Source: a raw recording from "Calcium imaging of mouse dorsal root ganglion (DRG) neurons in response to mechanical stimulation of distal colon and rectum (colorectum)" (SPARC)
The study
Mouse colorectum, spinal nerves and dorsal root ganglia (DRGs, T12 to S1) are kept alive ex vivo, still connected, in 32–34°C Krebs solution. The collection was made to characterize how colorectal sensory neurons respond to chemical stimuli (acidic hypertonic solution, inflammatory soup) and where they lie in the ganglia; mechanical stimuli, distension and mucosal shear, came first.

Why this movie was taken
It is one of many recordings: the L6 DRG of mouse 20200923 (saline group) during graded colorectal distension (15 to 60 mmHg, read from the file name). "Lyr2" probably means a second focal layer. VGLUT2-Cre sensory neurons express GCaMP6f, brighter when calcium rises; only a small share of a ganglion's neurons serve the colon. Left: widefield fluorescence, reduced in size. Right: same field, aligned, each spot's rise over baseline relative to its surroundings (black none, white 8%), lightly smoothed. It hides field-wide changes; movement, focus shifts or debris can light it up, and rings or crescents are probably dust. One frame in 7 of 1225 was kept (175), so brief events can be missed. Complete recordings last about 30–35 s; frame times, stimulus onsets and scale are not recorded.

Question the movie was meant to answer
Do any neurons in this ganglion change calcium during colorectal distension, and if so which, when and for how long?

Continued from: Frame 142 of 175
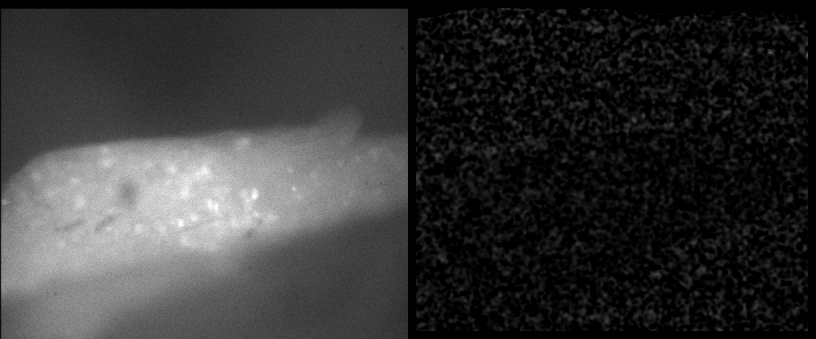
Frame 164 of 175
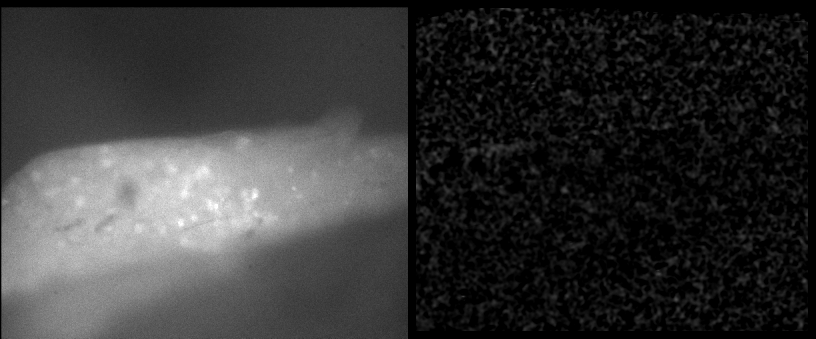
The candidate colorectal afferents stay quiet, giving the longest shared silence so far. From the blunt-tip neuron to the lower cell, none rises above the noise for another 4 s or so if the recording is complete. Earlier bouts took 2–3 s to clear, so a comparable one would have shown; a few isolated spikes could be missed. The ganglion is not pulled again either: it lies almost motionless near its resting position, for longer than any earlier pause between pulls. The simplest reading is that their drive has been withdrawn, as at the end of a distension series.

From about midway, the ganglion's upper border near the blunt end lights faintly, and small areas just beneath it fall below baseline. A slight settling or focus drift could do this. If those areas include the tip responders, calcium settling below a baseline raised by their earlier firing could add to the dip.

Silence without a pull argues against spontaneous bursting as the source of the earlier bouts.

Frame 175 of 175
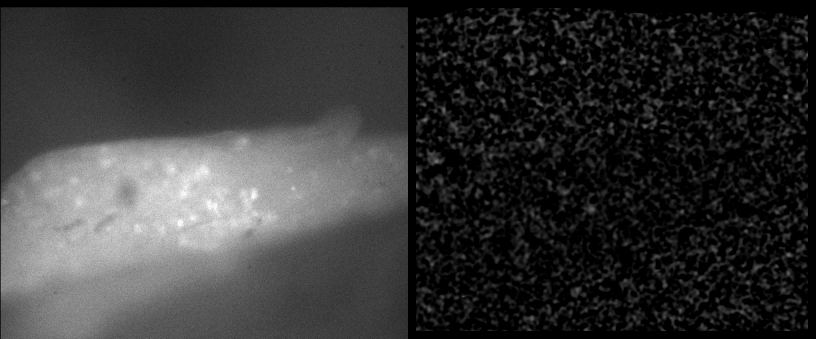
The candidate colorectal afferents stay quiet to the end, extending their shared silence to about 7 s if the recording is complete, with the ganglion unmoved near its resting position. The upper border stays faintly lit and the areas beneath it stay below baseline for most of this interval. A weak patch emerges at the blunt end over the last few sampled frames, but it lies on the border beside the tip neuron, whose own soma shows no sustained rise. Noise also rises even in the empty bath in the final frame, so no onset can be called.

Across the movie, about half a dozen neurons near the blunt end probably fired, always starting just after one of four abrupt pulls on the ganglion, each held about 4–5 s and the last the largest. The tip neuron fired at all four, ever more briefly; the others fired strongly at the first, less at the second and weakly thereafter, and the central cluster gave no convincing response. Four such pulls match four ascending distension steps, the last two probably noxious. Distension is therefore the likely drive, although pressure itself was not recorded.

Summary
The L6 ganglion houses sensory neurons, a few of which supply the colorectum. Stretch-evoked spikes that reach their somata let in calcium and brighten GCaMP6f. Times assume a complete recording.

The ganglion was abruptly pulled and released four times (frames 7–31, 40–64, 73–97 and 105–129), each hold lasting about 4–5 s with pauses near 1.5 s; the fourth pull was the largest, over twice the first. Within a few sampled frames of the first, roughly half a dozen somata near the blunt end rose together (frames 9–14). Some held until release while others faded, and most dimmed by frame 40. Several rose again at the second pull, adapted, then fired out of step (frames 58–64) before falling quiet. At the third and fourth pulls the tip neuron dominated, and the others rose only weakly. Two or three cells glowed briefly when the third and fourth pulls ended (frames 97–103 and 130–137).

From about frame 138 (24–27 s), nothing pulled the ganglion and no neuron clearly fired. The central cluster never gave a convincing response.

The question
Largely yes. About half a dozen neurons near the blunt end very probably changed calcium: the tip cell, its neighbour, a soma below the upper border, a lower cell above a dark streak with a fainter one beside it, and a cell further along that began as an elongated patch. A faint soma below the streaks probably joined. The tip cell rose at frames 9–10, 41, 74 and 106. It stayed above half its peak for about 3–4 s, then 2–2.5 s, then about 1.5 s twice.

The pulls serve as an indirect clock for distension. The published version of this preparation steps pressure through 15, 30, 45 and 60 mmHg for 5 s each and calls pressures above 20 mmHg noxious [PMC6513768]. Two other recordings of this ganglion under distension, at other focal layers, show pulls at the same times to within a frame, and an L2 ganglion from another mouse shows four growing pulls, whereas an S1 recording during mucosal shear does not show this pattern. Distension is therefore the likely drive, but pressure itself was not recorded and thresholds are inferred. Saturation at 8% hides true peaks in the map.

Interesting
First, the tip cell answered every step, including the first, presumably innocuous one, which is how low-threshold muscular or muscular-mucosal afferents are defined [PMC6513768]. Its rise nevertheless shrank to a little under half from first to last, and other cells nearly dropped out. Adapted endings, or responses limited to stretch onset, would explain this; defocus during the larger pulls explains only part. In another focal layer the matching soma barely responded to the first step but fired at the other three, so its threshold is not settled. Confidence is fairly high for the pattern, low for the cause. Randomised pressure order with refocusing would test it.

Second, the first response lasted until release in several cells, while later ones faded during the hold, and some cells glowed on release. These glows may be discharge on unloading or residual calcium coming back into focus. Confidence is moderate for the first point, low for the second. Faster, volumetric imaging with recorded pressure would separate them.

Third, the responders cluster near the blunt end and are not the brightest cells at rest. In other L6 ganglia only high-threshold muscular afferents cluster, toward the caudal part [PMC6513768]; the orientation here is unknown, and this focal plane alone could produce the grouping. Confidence is moderate for the pattern, low for its meaning. Retrograde tracing from the colorectum would test it.

